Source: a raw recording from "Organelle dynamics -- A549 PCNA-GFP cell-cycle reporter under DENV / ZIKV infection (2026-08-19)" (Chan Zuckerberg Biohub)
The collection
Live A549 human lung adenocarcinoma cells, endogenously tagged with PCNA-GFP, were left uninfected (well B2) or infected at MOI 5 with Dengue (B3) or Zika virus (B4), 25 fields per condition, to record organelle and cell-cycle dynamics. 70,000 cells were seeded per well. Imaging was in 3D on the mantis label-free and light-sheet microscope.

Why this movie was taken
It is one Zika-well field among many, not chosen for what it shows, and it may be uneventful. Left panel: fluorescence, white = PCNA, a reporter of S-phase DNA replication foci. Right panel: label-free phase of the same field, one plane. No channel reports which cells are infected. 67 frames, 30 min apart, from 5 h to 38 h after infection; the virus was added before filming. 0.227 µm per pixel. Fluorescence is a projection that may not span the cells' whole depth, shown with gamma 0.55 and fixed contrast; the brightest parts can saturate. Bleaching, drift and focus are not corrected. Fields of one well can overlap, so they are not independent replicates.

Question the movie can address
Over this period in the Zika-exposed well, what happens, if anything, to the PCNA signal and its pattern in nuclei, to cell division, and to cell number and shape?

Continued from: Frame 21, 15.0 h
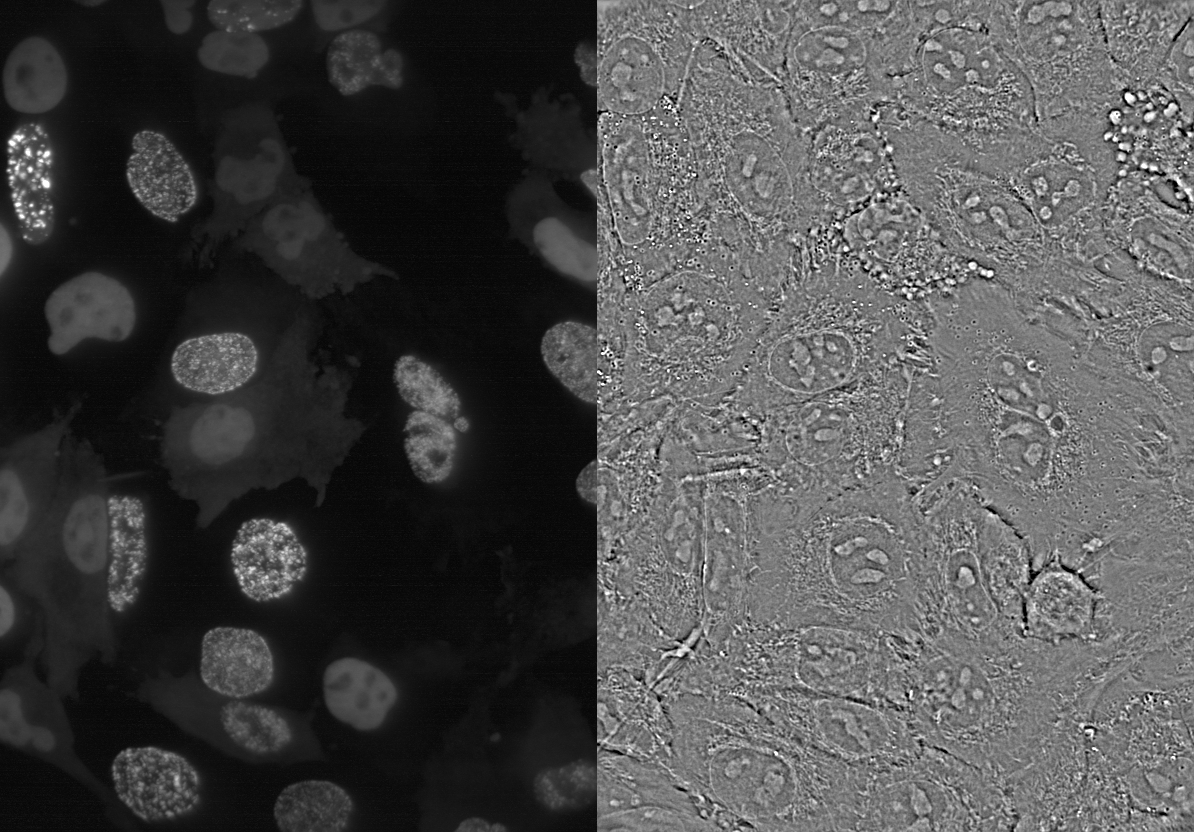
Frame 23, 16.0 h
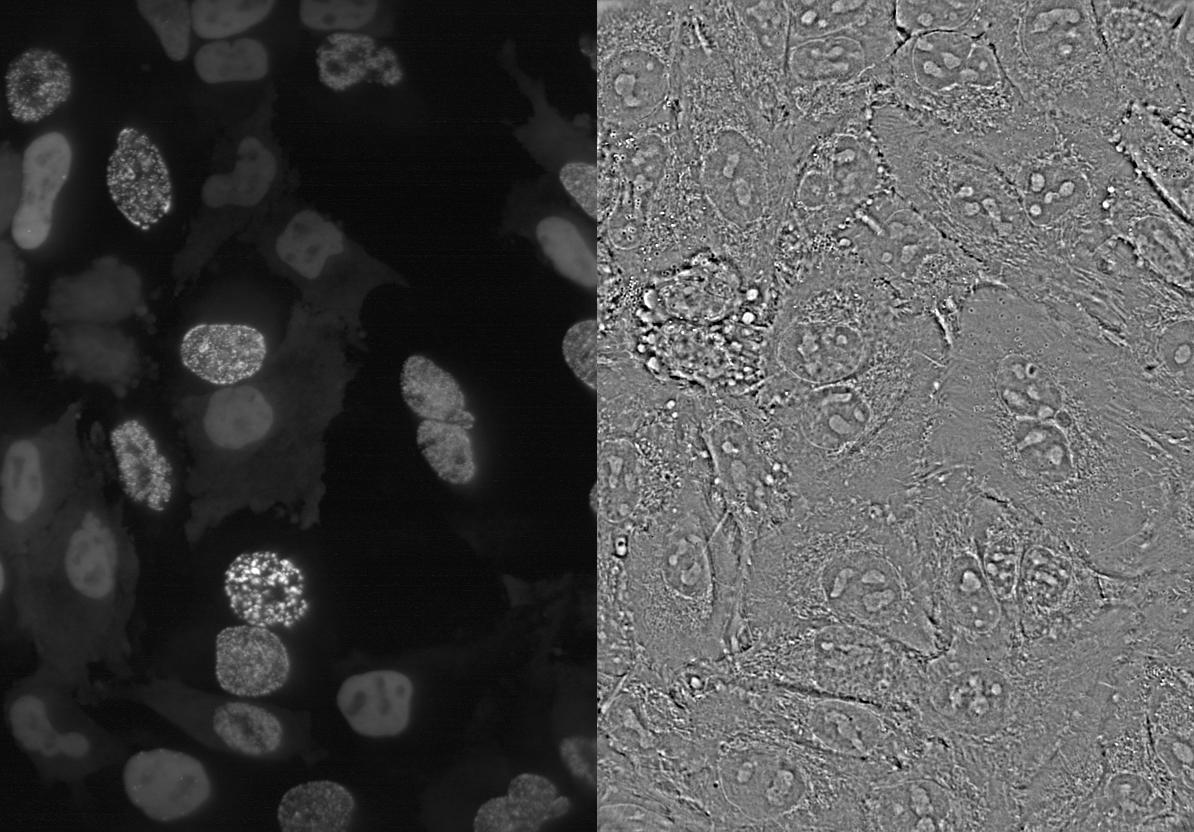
The cell cycle keeps turning at every stage. The indented left cell, in G2 since about 13 h, loses its nuclear envelope and rounds up by 15.5 h. By 16.0 h it is a two-part, blebbing mass with dim PCNA in both halves, consistent with cytokinesis. Its G2 lasted roughly 2-3 h, again arguing against a block there.

The elongated left-edge nucleus drops its large late-S clumps by 15.5 h and becomes smooth, as clamps leave finished DNA. A lower-left nucleus follows by 16.0 h, keeping only a few tiny dots. The round nucleus below centre gathers PCNA into bright clumps, moving towards late S, while the smooth upper-left nucleus gains foci by 16.0 h and is probably entering S phase.

The division that showed only one clear product now has two adjacent flat cells with nucleoli, so it probably finished normally, still without detectable PCNA. The upper-right cell loses most of its blebs and stays attached, making early death less likely.

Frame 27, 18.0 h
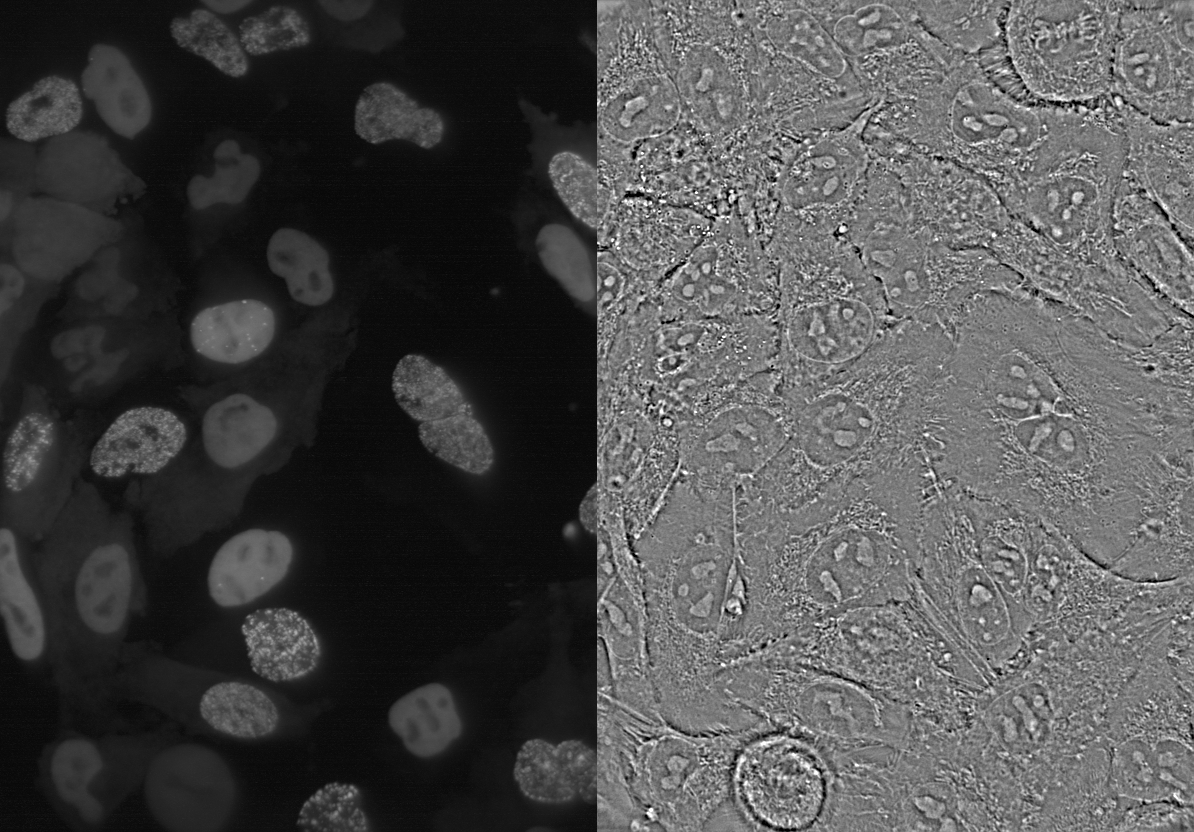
Three nuclei finish replicating in quick succession. In the round nucleus below centre, PCNA drops from bright clumps to a few spots by 16.5 h and is nearly smooth by 17.0 h. The central oval nucleus coarsens to large late-S spots at 17.5 h, then clears within half an hour except for a few tiny dots, and the upper-left nucleus also turns smooth by 18.0 h.

Cells that finished earlier now divide. The left-edge G2 cell is pinching in two by 17.5 h and its halves flatten by 18.0 h. The large lower-left cell is rounded with PCNA spread throughout at 18.0 h, entering mitosis. Both spent about 2 h in G2, so that step is not visibly lengthening. A top cell without detectable PCNA aligns chromosomes, while the indented cell's daughters flatten and rebuild dim nuclei.

Two neighbouring top nuclei, probably sisters, enter S phase about half an hour to an hour apart: one has foci by 16.5 h, the other clearly by 17.5 h. A smooth left-edge nucleus follows by 18.0 h. The multinucleate cell keeps fine foci, so it is still replicating. No death is evident.

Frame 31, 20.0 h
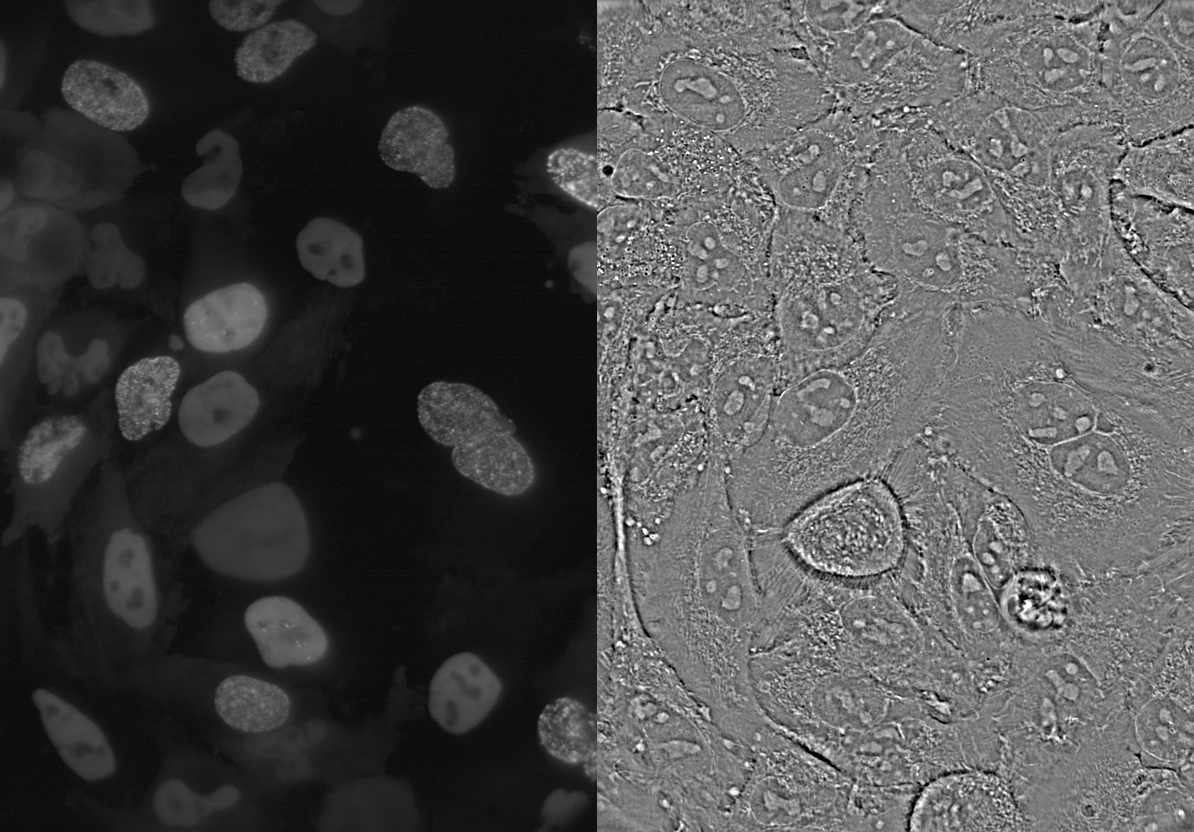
The first likely death in this field appears while replication and division carry on around it. One of three small neighbouring cells right of centre, with no detectable PCNA, blebs violently at 18.5 h, then stays a shrunken cluster of refractile blebs and is a compact round body by 20.0 h. A dividing cell would have split and respread by then, so apoptosis is likely. Its cause is unknown, since a single death could be viral or spontaneous.

In the nucleus below it to the left, PCNA coarsens into large late-S clumps by 19.5 h, then turns nearly smooth by 20.0 h, entering G2. The cell just above, nearly smooth since 17.0 h, has lost its envelope and is rounding with retraction fibres. A bottom-edge cell, smooth from 18.5 h, is probably entering mitosis too. These G2 phases, about 3 h and 1.5 h, show no consistent delay.

The large lower-left cell splits by 18.5 h and flattens. The multinucleate cell still has fine foci six hours on, so its S phase is continuing.

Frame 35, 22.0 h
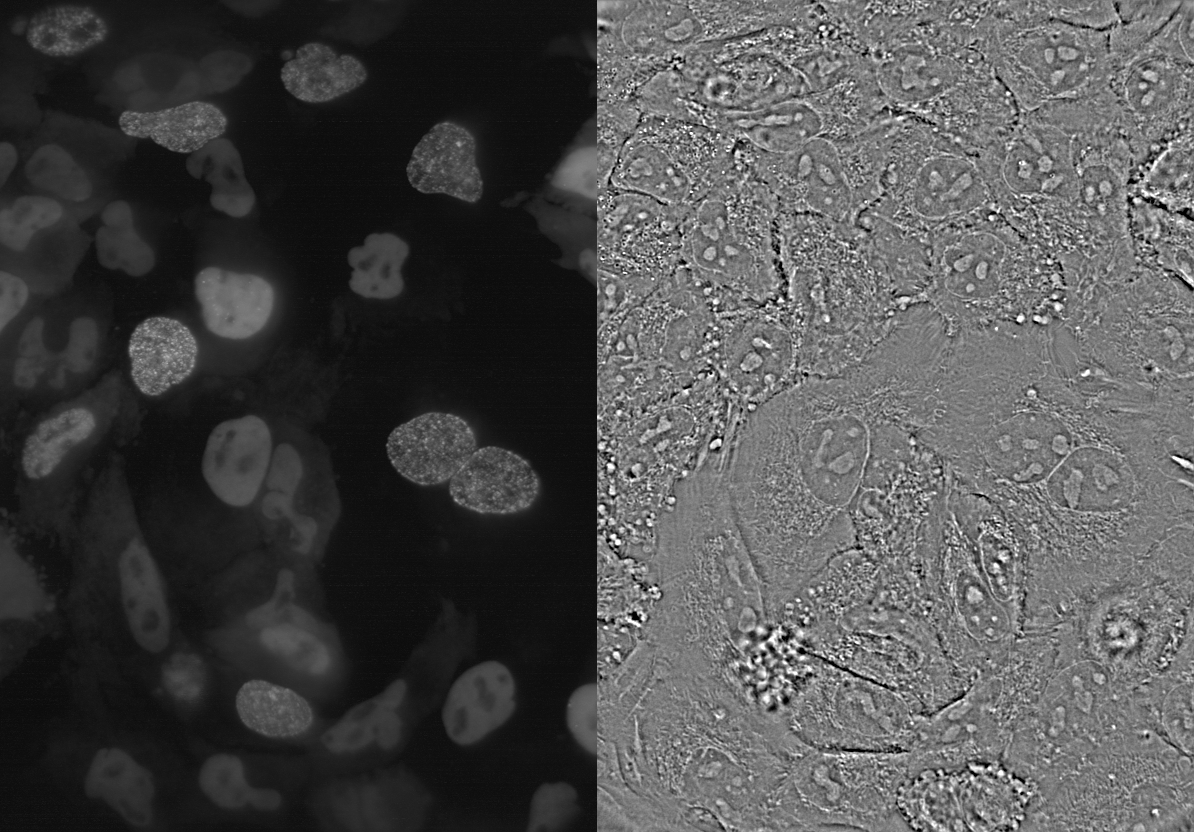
A second cell probably dies, this time one with visible PCNA. The spindle-shaped cell at the lower left has an intact, smooth nucleus at 20.0 h. By 20.5 h it has collapsed into a refractile, blebbing mass, and its PCNA then breaks into small rounded remnants. It never makes two daughters, which fits apoptosis, but two deaths cannot identify a viral cause. The first dying cell's compact body has drifted away and blurs into a disc with a refractile core, suggesting detachment, although respreading is not excluded.

Division continues nearby. The rounded central cell splits by 20.5 h and both daughters rebuild nuclei by 21.5 h, one of them lobed. The bottom-edge cell is in two parts by 21.0 h, and a top cell with dim PCNA rounds and divides. By contrast, the bright central oval nucleus, smooth but for a few tiny dots since 18.0 h, is still intact at 22.0 h. Four hours is the longest G2 so far, and the dots may be unfinished replication or repair.

Two right-edge nuclei lose their large late-S clumps, at 21.5 h and 22.0 h, entering G2. The multinucleate cell's two main nuclei keep fine foci after about eight hours, so their S phase is unfinished.

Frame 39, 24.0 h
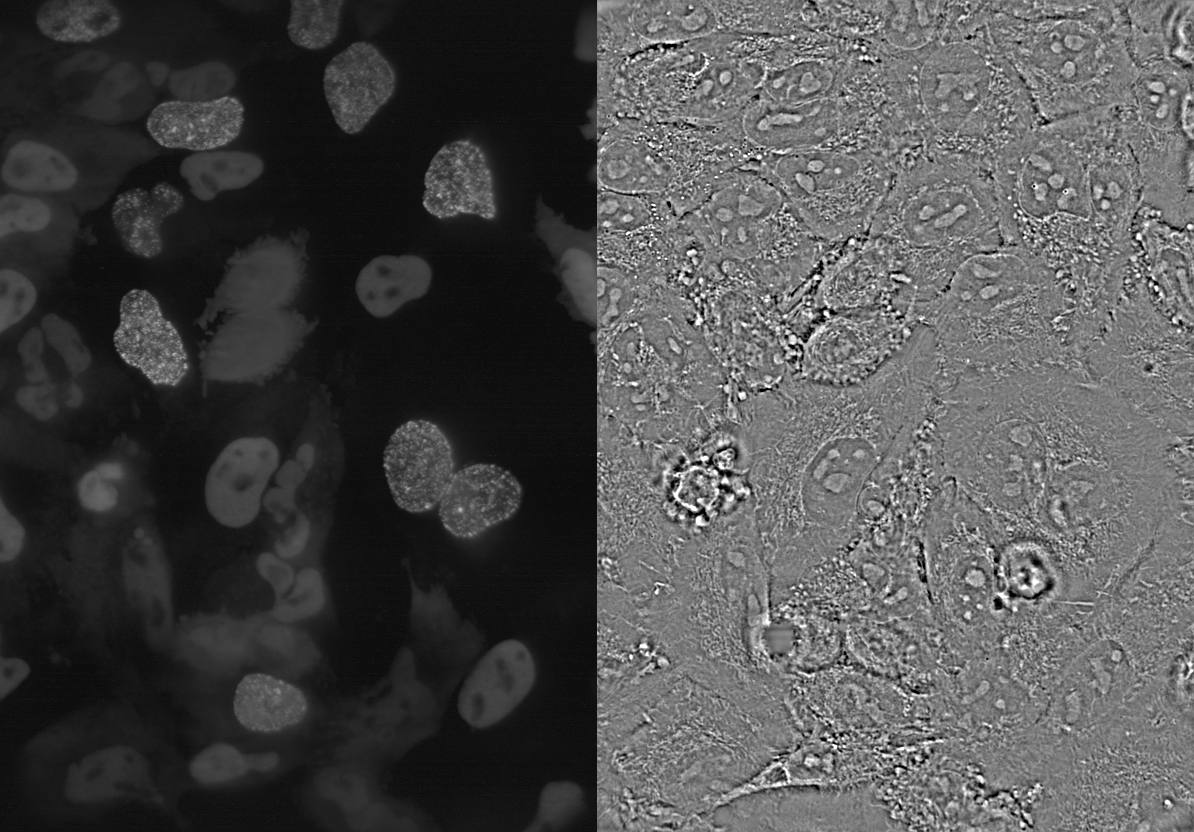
Cell death becomes more frequent and now takes a cell that was copying its DNA. A left-hand cell whose nucleus had held foci since 18.0 h blebs all over by 22.5 h; the foci blur into a shrunken, bright, elongated nucleus through 23.5 h, and by 24.0 h it has collapsed into a compact body with condensed PCNA, probably apoptosis. A right-of-centre cell without detectable PCNA also goes from flat to blebbing by 22.5 h and ends as a small refractile body. Without an infection marker, a viral cause for these deaths remains a guess. The earlier spindle cell's remnants disappear by 24.0 h, probably by detaching.

The bright central nucleus loses its last dots by 22.5 h and reaches probable metaphase at 23.0 h, where chromosomes exclude PCNA from a band. Its G2 therefore lasted about 5 h, against 1.5-3 h in earlier cells, so this cell was delayed. It splits by 23.5 h, and the daughters are spreading by 24.0 h. The lower cell that finished replicating at about 20 h also rounds at 22.5 h and divides by 23.5 h, and a right-edge cell rounds by 23.0 h. A lobed upper-left nucleus gains foci at 24.0 h, probably entering S phase. The multinucleate cell's nuclei are still replicating after ten hours, with somewhat coarser foci.

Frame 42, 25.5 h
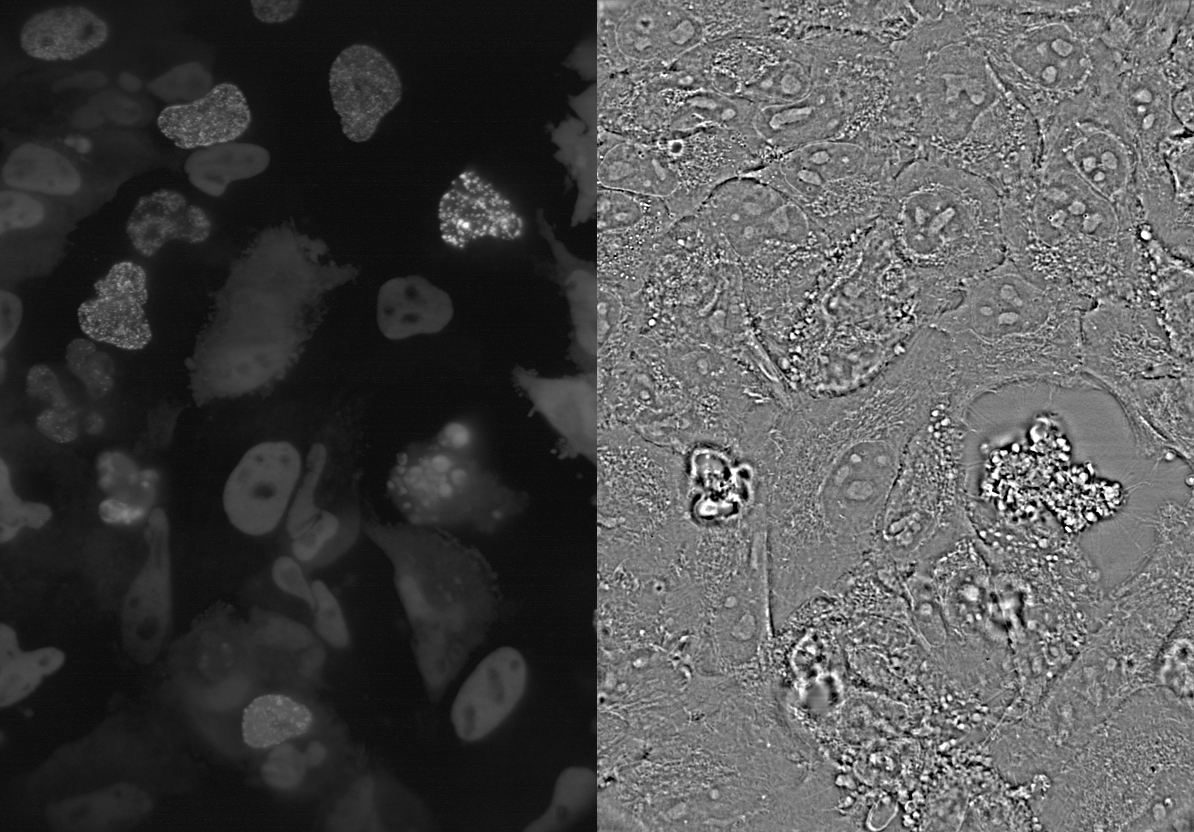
The multinucleate cell dies before completing its prolonged S phase. Its two touching, foci-filled nuclei have become shrunken, bright masses without foci by 24.5 h, as the broad cytoplasm collapses into blebs. By 25.0 h PCNA fills rounded fragments, and the cell has left a bare gap in the monolayer. This fits apoptosis; abnormal ploidy and replication stress are plausible contributors, but infection cannot be excluded.

The two central daughters recover poorly. They stay pressed together as an elongated, fringed mass with no clear boundary in the PCNA signal by 25.0 h, so either they overlap or the furrow regressed; these frames cannot separate the two. PCNA is still mostly cytoplasmic about two hours after splitting, with only a faint nucleus at one end, whereas earlier daughters showed distinct nuclei within about an hour. Nuclear rebuilding or import may be impaired, and these daughters come from the cell with the long G2.

Replication continues elsewhere. The upper-right nucleus gathers PCNA into large late-S clumps. The lobed left-hand nuclei gain faint foci by 25.5 h, probably entering S phase some nine hours after their mother, the indented cell, divided.

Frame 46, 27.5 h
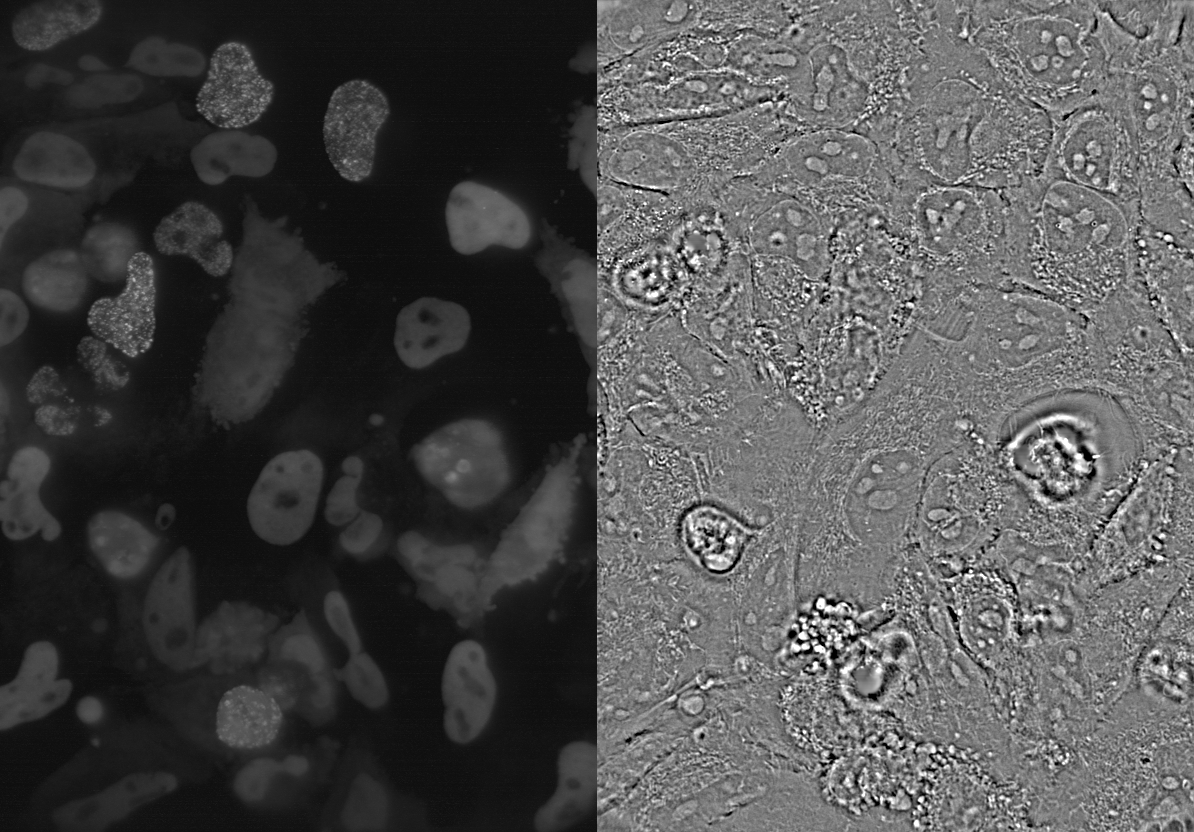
Nuclear confinement of PCNA is failing or delayed in several cells, while replication and division continue in others. The central daughters still have PCNA throughout their fringed cytoplasm at 27.5 h: about four hours after splitting, their nuclei are only about 1.3-1.5 times as bright as the cytoplasm, against five- to sixfold at the same age in a daughter of the 13 h division. This is no longer a brief lag. A cell at the right edge spreads towards the gap with PCNA similarly diffuse, and one below the gap retracts around a misshapen nucleus. Poor nuclear import or a leaky envelope could explain this. In other cells, Zika infection reduces the nucleoporins TPR, Nup153 and Nup98, probably through the viral protease [PMC7354628], but a viral cause here is a guess.

The dead multinucleate cell's fragments merge into a rounded, swollen body by 27.0 h, perhaps secondary necrosis, as neighbours narrow the gap. A lower cell, probably a daughter of the 23.5 h division there, had kept its PCNA diffuse and abruptly blebs at 27.5 h, possibly another death.

The upper-right nucleus loses its late-S clumps by 26.5 h, entering G2. A left-hand cell rounds at about 26.0 h and forms two adjoining bodies by 27.5 h, either cytokinesis or detachment.

